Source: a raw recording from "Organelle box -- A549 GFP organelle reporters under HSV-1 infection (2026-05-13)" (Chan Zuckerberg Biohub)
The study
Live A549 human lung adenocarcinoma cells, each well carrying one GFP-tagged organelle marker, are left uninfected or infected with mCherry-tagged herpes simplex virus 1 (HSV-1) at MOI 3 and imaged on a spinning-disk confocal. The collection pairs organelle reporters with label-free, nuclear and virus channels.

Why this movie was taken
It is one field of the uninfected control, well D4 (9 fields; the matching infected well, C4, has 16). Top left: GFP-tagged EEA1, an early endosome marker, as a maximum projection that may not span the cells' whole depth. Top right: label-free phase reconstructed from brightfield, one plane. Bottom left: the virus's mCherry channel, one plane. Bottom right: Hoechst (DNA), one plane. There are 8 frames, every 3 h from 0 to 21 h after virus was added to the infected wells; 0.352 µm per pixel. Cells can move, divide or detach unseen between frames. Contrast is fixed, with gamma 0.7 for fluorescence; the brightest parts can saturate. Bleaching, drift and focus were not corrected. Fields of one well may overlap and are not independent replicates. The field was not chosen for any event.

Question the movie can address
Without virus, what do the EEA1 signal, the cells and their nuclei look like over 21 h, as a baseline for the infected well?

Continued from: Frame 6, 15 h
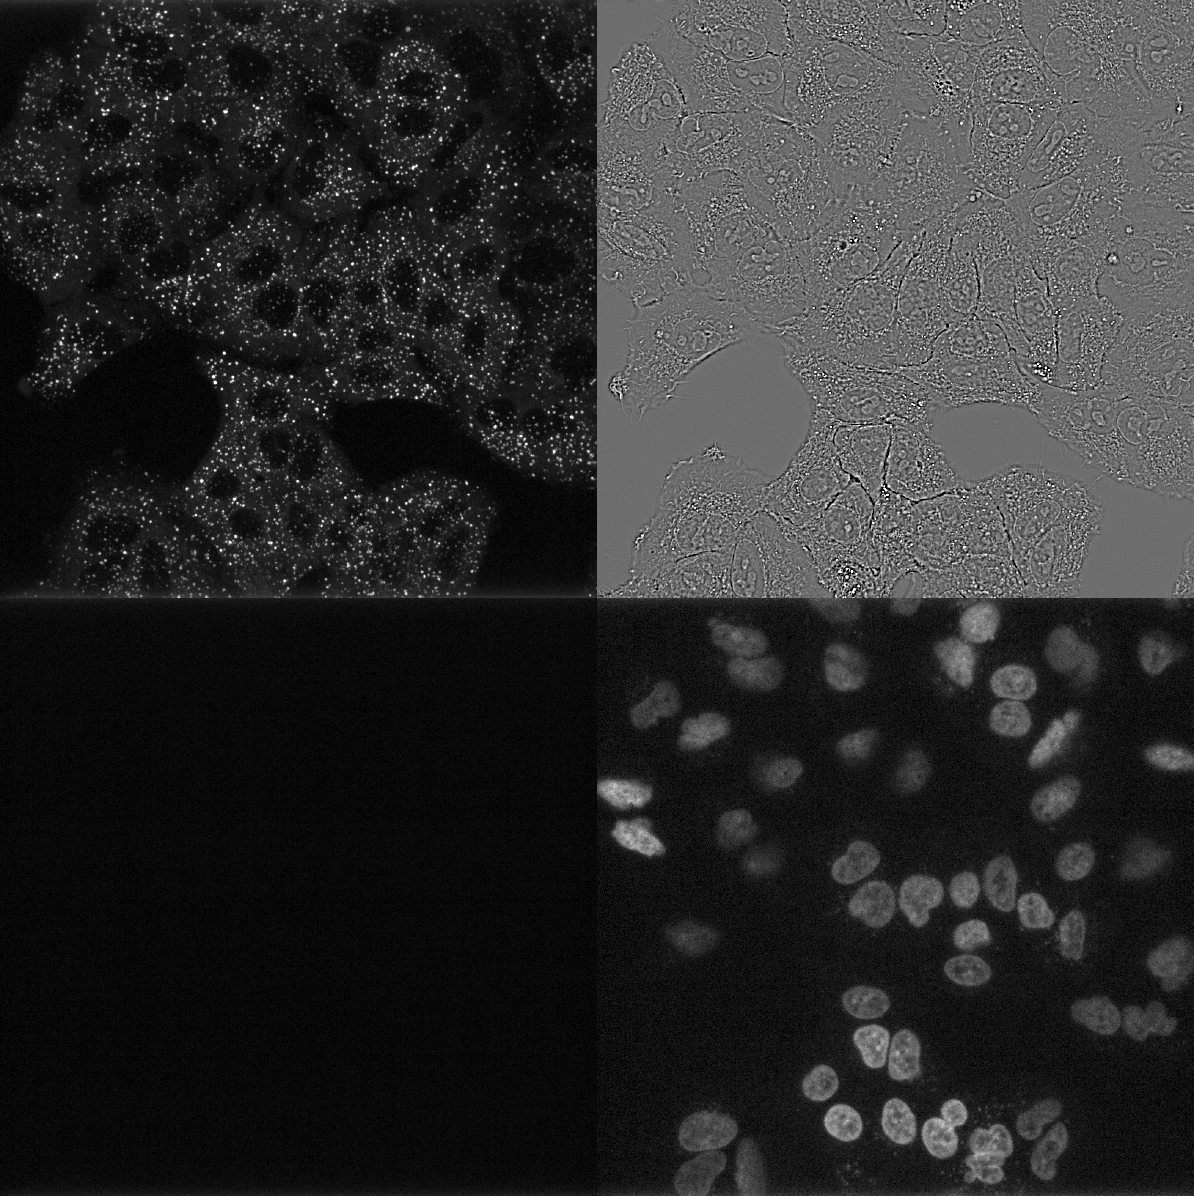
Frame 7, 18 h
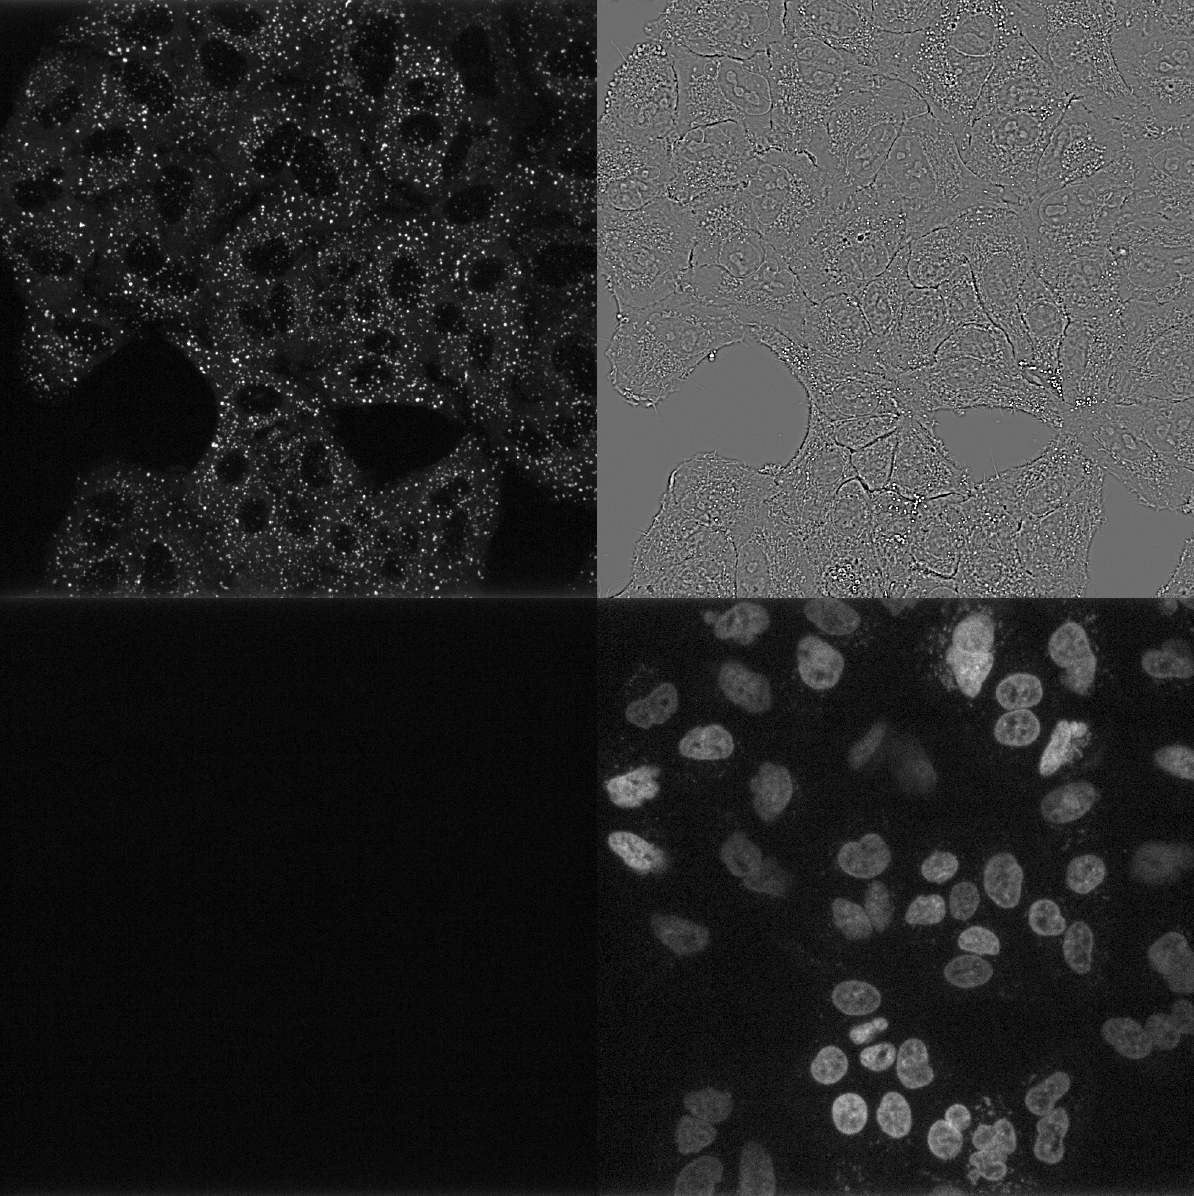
Four more cells have probably divided unseen, and sheet edges have met across free substrate. In the bridge between sheets, one bright nucleus has been replaced by two small, compact ones, probably recently formed. Two nuclei in the former oval island and one in the lower left sheet have also each given way to a smaller pair. The lower sheet now touches the right-hand sheet, so the middle gap is enclosed by cells.

The ragged nuclei at the left edge are still irregular and bright at least 3 h after their probable division, so either they are recovering slowly from mitosis or the irregularity is lasting. In the upper sheet, the two bright nuclei that came from the upper 0 h metaphase still abut, as they have since 3 h, so these sisters have stayed together. Hoechst-positive specks around them are more numerous in the sharp focus here and lie in granule-rich cytoplasm, which fits dye in lysosomes but does not prove it.

EEA1-positive endosomes are dispersed, and the perinuclear bias inherited by the large upper cell's two daughters has largely gone, so that clustering was temporary. The virus channel stays dark.

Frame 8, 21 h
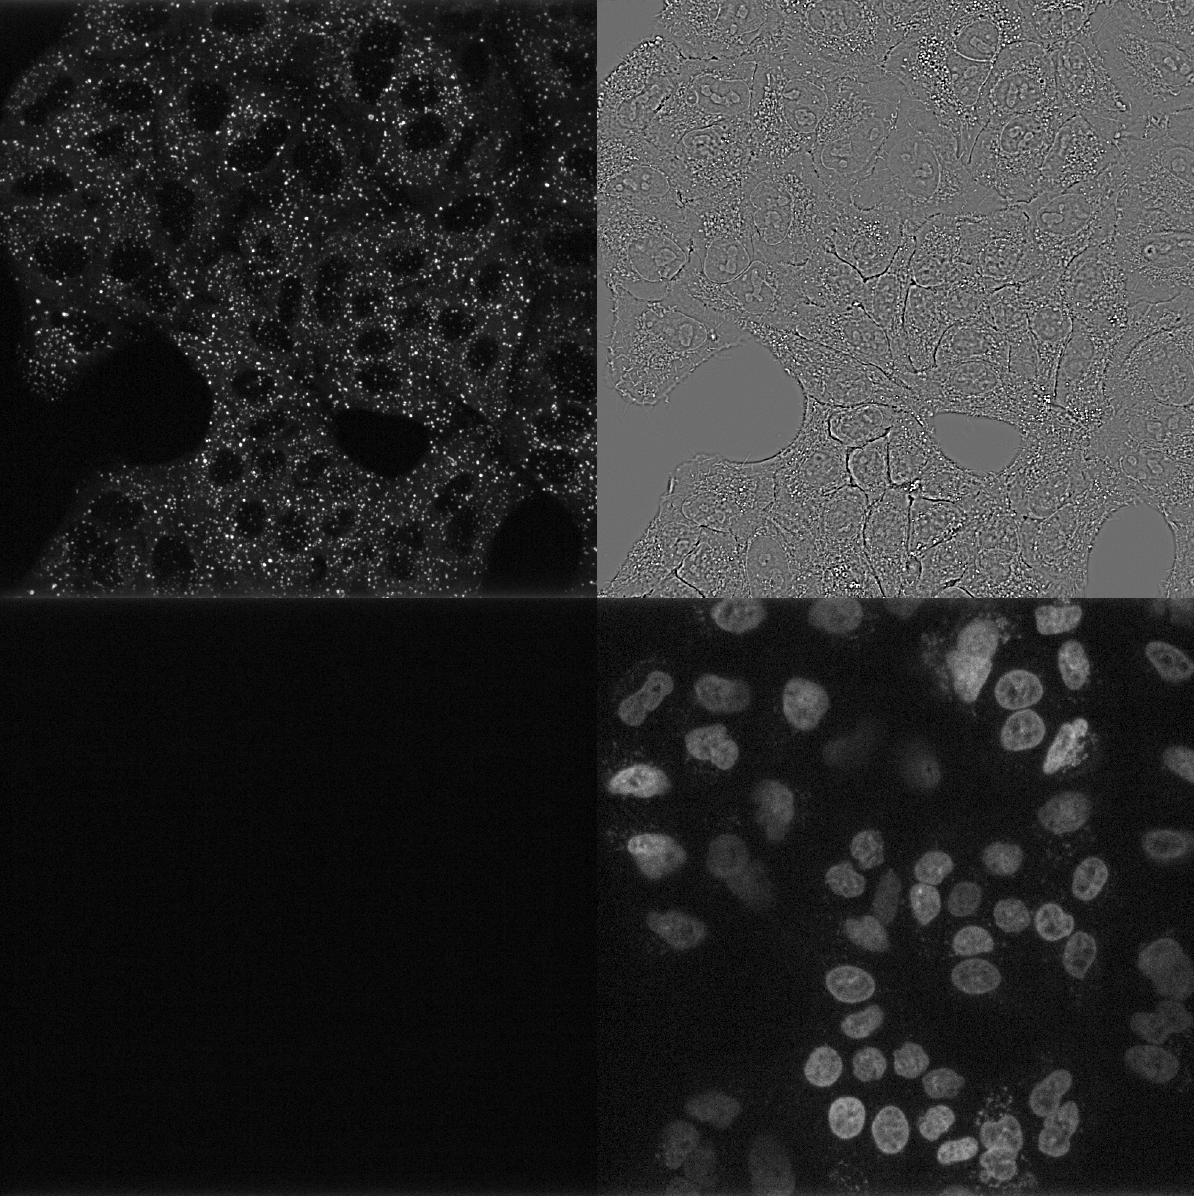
Four more cells have probably divided unseen, so this uninfected culture is still proliferating at 21 h. In the former oval island, a notched nucleus and a large oval one have each given way to a smaller pair. A bilobed nucleus in the bridge between the sheets has done the same. In the lower sheet, a dumbbell nucleus that had kept one small lobe since 0 h has been replaced by two nuclei of similar size with a new cell border between them, so irregular nuclear shape need not stop division. A bilobed nucleus in the upper sheet may be a fifth case, unless it was two overlapping nuclei that separated. The compact bridge pair from 18 h has broadened and dimmed, consistent with chromatin opening after mitosis.

The ragged nuclei at the left edge are now smoother, which favours slow post-mitotic recovery, though rotation or focus could contribute. The abutting sister nuclei and their surrounding specks persist.

Cells have narrowed the enclosed gap from about 47 to 32 µm, cutting its area by about a third, probably by crawling, perhaps with contractile edge actin. The right-hand sheet is also closing around the lower-right gap.

EEA1-positive endosomes remain abundant, dispersed puncta and the virus channel stays dark, so the baseline combines stable endosomes with changing nuclei and crowding.

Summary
GFP-tagged EEA1 marks early endosomes, where EEA1 is known to tether incoming vesicles for fusion and cargo sorting. The uninfected A549 cells kept these endosomes as abundant puncta while dividing, spreading and filling open substrate.

At 0 h, two cells were in metaphase and a third pair was finishing division; by 3 h, all had rebuilt interphase nuclei. Paired daughter nuclei then suggested about 19 further divisions between 3 and 21 h, none caught in mitosis. Nuclei in view rose from roughly 35 to 60, although migration and focus also affect that count.

The crowded oval island flattened into separate cells by 6 h, two sisters bridged the sheets by 12 h, and meeting sheets enclosed a gap by 18 h, which was narrower at 21 h. Bare substrate fell from about 24% to 8% of the field. A marked perinuclear endosome cluster at 12 h was shared by both daughters at 15 h, after that cell's probable division, and had largely dispersed by 18 h.

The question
The movie answers this clearly for overall appearance, but only partly as a quantitative baseline. Without virus, EEA1 stays punctate, mostly dispersed and outside nuclei from 0 to 21 h, and the virus channel stays dark. Puncta density over cells barely changes, at about 33 to 34 per 1000 µm², and their size hardly alters. Their median peak brightness falls about 14%, with a similar fall in the cytoplasmic haze and in puncta of two other fields of this well, so bleaching is the simplest explanation, though focus or crowding could contribute. In one infected field, the same count fell from 35 to 3 per 1000 µm² by 21 h while the virus signal rose, so the baseline's stability is informative.

Cells become more crowded, and many nuclei become smaller and dimmer, while lobed shapes occur throughout. Hoechst dimming affects the whole field and is not by itself a sign of chromatin change. The 0, 12 and 21 h frames show this best. Divisions are mostly inferred across 3 h gaps, and one field cannot show variation between wells.

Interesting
1. Lobed nuclei form after mitosis. The lower metaphase cell at 0 h gave a pair already lobed at 3 h and still indented at 21 h. Chromosome missegregation or uneven lamina assembly could explain this. The persistence is fairly certain, the cause is not. Irregular shape did not stop division: a dumbbell nucleus present since 0 h gave two similar nuclei by 21 h. Test with histone and lamin reporters imaged every few minutes, with and without Hoechst.

2. Endosomes gathered beside one nucleus at 12 h, before that cell probably divided. Rab5 endosomes are known to cluster at spindle poles in late G2 or prophase [PMC6163544], so this could reflect microtubule transport before mitosis, or chance, since dense patches occur in other cells from 0 h. Confidence is low, with one cell. Test with cell-cycle and centrosome reporters, and dynein inhibition.

3. Hoechst-positive specks surround some nuclei. They were already visible near the upper sister pair at 3 h, and are more widespread at 21 h; another uninfected field shows them too. Lysosomal dye, mitochondrial DNA or debris could produce them. Their presence is fairly certain, their identity unknown. Test with LAMP1 and mitochondrial markers, and an unstained control.

